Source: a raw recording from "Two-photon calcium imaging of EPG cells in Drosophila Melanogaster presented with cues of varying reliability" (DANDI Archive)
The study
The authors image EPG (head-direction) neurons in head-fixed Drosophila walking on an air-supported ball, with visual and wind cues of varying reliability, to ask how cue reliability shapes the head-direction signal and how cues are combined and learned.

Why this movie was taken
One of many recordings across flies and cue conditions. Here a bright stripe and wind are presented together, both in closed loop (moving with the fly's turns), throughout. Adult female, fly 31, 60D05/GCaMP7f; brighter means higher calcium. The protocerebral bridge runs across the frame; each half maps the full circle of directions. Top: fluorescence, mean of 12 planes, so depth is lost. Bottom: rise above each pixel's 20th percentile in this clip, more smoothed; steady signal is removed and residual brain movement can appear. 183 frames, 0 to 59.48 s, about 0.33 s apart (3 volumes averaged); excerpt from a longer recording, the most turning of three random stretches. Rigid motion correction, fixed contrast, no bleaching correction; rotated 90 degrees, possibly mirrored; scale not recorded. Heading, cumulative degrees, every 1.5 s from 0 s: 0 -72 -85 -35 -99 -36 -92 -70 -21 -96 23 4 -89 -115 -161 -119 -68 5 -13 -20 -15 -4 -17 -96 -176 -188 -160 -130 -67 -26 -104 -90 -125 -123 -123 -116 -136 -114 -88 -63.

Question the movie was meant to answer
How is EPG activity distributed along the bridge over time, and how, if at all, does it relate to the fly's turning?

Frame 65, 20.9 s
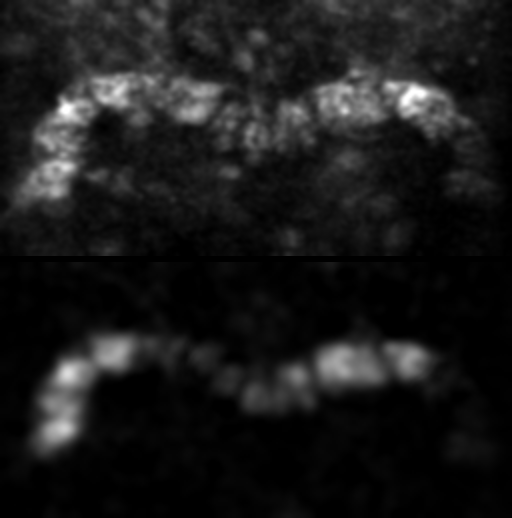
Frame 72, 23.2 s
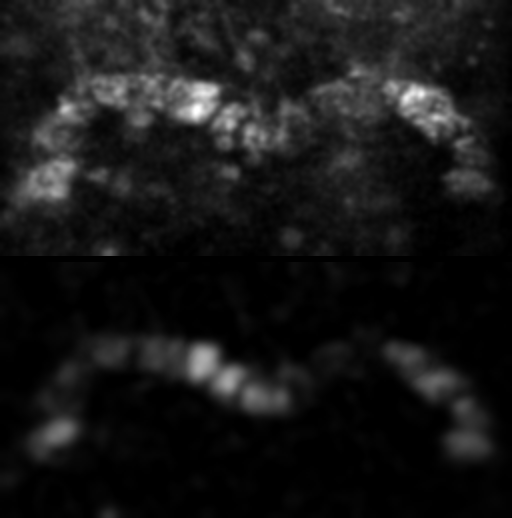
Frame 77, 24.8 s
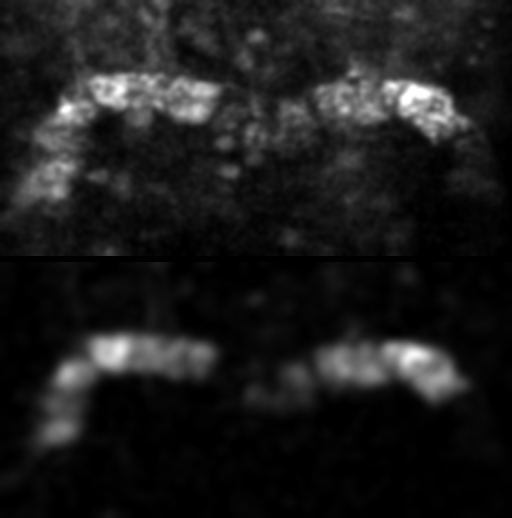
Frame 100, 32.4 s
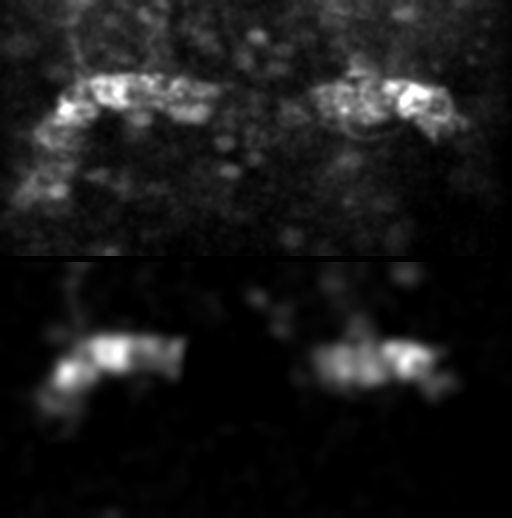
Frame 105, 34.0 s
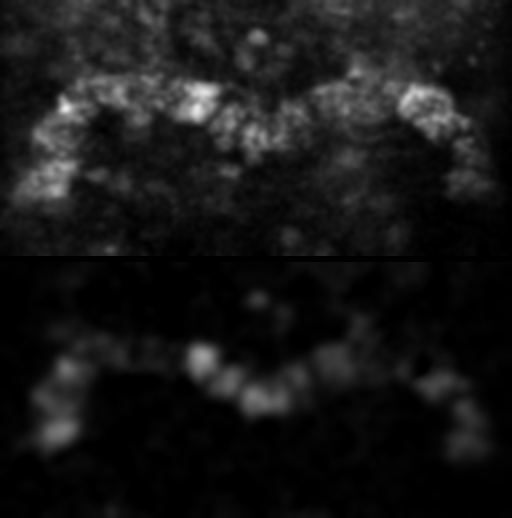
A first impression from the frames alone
Headings roughly 165 to 170 degrees apart produce nearly the same EPG pattern. At 25.5 s (heading 5) and at 38.6 to 38.9 s (near -160), EPG calcium occupies almost the same lateral set in the first half and almost the same inner-to-outer-middle set in the other. The patterns at 20.9 to 21.9 s (-161 to about -119) also overlap it. Near -90 the active set lies roughly opposite on the ring. So the bump seems to complete nearly a full circle for about half a turn of sampled heading, reversibly, out and back. This is more specific than a general 'gain above one': the compass would be nearly ambiguous for opposite headings. The notes put this fly's wind-only gain near one, so the state may be condition-dependent, perhaps through conflicting cue and self-motion gains or a remapped ring-neuron map. A heading-scaling error, hidden turns or a nonlinear bridge-to-angle map are mundane alternatives.

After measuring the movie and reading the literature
Fly's compass overshoots many turns in one clip
For a minute one fly's brain compass tended to swing further than the fly turned, clearly so in 8 of 14 large turns, so a few opposite headings gave similar activity, but most opposite headings still looked different.

Two tests the claim needs could not be run: comparing bump motion with full-rate heading, stripe and wind positions, and comparing this fly's paired-cue clip with its stripe-only block. Cause and condition dependence are therefore untested.

EPG neurons form the fly's compass: one patch of activity, the bump, moves around a ring and appears twice along the protocerebral bridge. With a closed-loop cue it should travel 360 degrees per full turn. The first reader saw that frames at headings about 165 degrees apart looked alike and proposed that the bump nearly completes a circle for half a turn.

The cited frames do match: correlation 0.78-0.81 and phases 37-38 degrees apart, under one glomerulus. But they are favourable. Of 34 sampled pairs 150-195 degrees apart, only 7 fall within 45 degrees; the median difference is 89 degrees. Opposite headings were typically a quarter-ring apart, so the compass was not two-fold ambiguous.

What holds is an overshoot. The bump moved over 1.25 times as far as the heading in 8 of 14 large turns and further than the heading in 10 of 14. A fit insensitive to unwrapping gives gain 1.55 (1.25-1.85) for the clip and 1.75 for the first 33 s. Both bridge halves and a glomerulus-based angle agree. Surrogates with gain 1 and equal noise never reached these values (0 of 400).

Several measurements weaken it. Without the two largest excursions gain is 1.40 and scarcely better than 1; odd and even samples give 1.35 and 1.75; the step-to-step slope is 1.17; after 34.5 s the fit is weak; and during fast shifts the bump dims and doubles, so its path is unresolved.

Among controls, the decoder returns 1.00 in two stripe clips and 0.85 in this fly with wind alone; two narrow-range clips give 1.25-1.30. One of these, fly 47 with wind alone, overshot in 2 of 3 turns, against anything special to paired cues.

Smoothed heading is an unlikely cause, since slow turns overshoot more than fast ones. Averaging planes and volumes could blur fast shifts but not enlarge slow excursions (inference). The clip was selected for turning. Block-specific under-reading of ball yaw remains open.

The paper measures offset consistency, which presumes unit gain; the passages read report no such slope. Its figures could not be seen. The nearest paper opened, PMC5440168, describes drift in darkness and large bump movements during small turns under P-EN block. What remains is an overshoot in one intact fly with two aligned cues, in one minute: a lead for a gain analysis of the full session, not an established effect.

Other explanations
1. A true two-fold compass (gain 2, opposite headings identical), about 5%. Against: only 7 of 34 opposite pairs within 45 deg; gain 2 fits worse than 1.55 (R 0.74 against 0.80). For: the first-33-s total-least-squares slope is 1.96.

2. Heading-tracking or calibration error specific to this block (yaw under-read), about 20%. For: full-rate ball and cue positions are not available. Against: the same fly's wind clip is near 1 over a full turn and flies 39 and 41 give 1.00, so it is not a dataset-wide scale error.

3. Smoothing of heading attenuates fast turns (LOWESS), about 10% as main cause. Against: slow components overshoot more (2.0-2.4) than fast ones (1.3-1.6); in simulation smoothing alone reached at most 1.18, using a Gaussian stand-in rather than their filter.

4. Gain 1 with drift or offset jumps, about 15% as sole cause, and likely contributing after 33 s. For: dim, doubled patterns at 33.7-34.0 and 52.6-53.3 s; gain 1 is nearly as good once the two big excursions are dropped. Against: 0 of 400 noise-matched surrogates and the reversible 15-25.5 s excursion (ratios 1.81 out, 2.27 back).

5. Hidden turns or timing between 1.5-s samples: a hidden whole turn would not alter circular fits; lags 0-0.5 s all give 1.5-1.6, but the odd/even difference shows sparse sampling matters.

6. Nonlinear bridge-to-angle map: glomerular indexing changes nothing.

7. Image processing: averaging 12 planes and 3 volumes blurs fast shifts and can merge old and new patterns (33-34 s) but would not enlarge a slow, reversible excursion. Excerpting matters: the clip was picked for most turning among three random stretches, so it may not represent the session.

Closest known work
Nearest: PMC5440168 (opened by keyword plus part of the Discussion): EPG bump change compared with heading change during turns, in darkness; the bump tracks heading with drift, and 'large movements across the ellipsoid body even during small turns' occur when P-EN output is blocked, with low bump amplitude suggested as destabilising. Same: bump motion exceeding the turn. Left as new: an intact fly with two aligned closed-loop cues, one clip.
PMC12321575 (opened; source paper): same data and protocol; reports accuracy, width and offset remapping between cues, not a gain above 1.
PMC9286743 (opened by keyword): a model learns path-integration gains 0.25-4.5 under imposed visual/self-motion mismatch; cites Seelig and Jayaraman 2015 for variable tracking in darkness (correlations 0.3-0.95) and no significant effect of light-phase gain on dark gain. Differs: simulation.
PMC12724720 (opened by keyword): bump-cue offsets consistent with a cue, variable in darkness. Differs: no gain.
PMC11065082 (not opened, abstract only): ring-attractor gain recalibration theory.
Papers on symmetric scenes producing repeated compass positions were searched for and not found in this index, so that lead is untested.

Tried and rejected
Unwrapped regression over the full clip (r 0.32): the unwrapping at 33-34 s is ambiguous, so circular-linear fits were used. PCA phase: unwraps differently around 53 s, so not used for totals; its circular gain is 1.75. Incremental slope between samples (1.17): speaks against a large gain, but drops steps above 170 deg and is diluted by timing error (the gain-1 clips give only 0.36 and 0.76 by it). Resolving the bump's travel at 33.3-34.3 s from ring-sorted profiles: both routes brighten slightly, inconclusive. In fly 41 the unwrapped bump total is 0.53 of heading, although its circular gain is 1.00, so unwrapped ratios are unreliable in that dim clip.

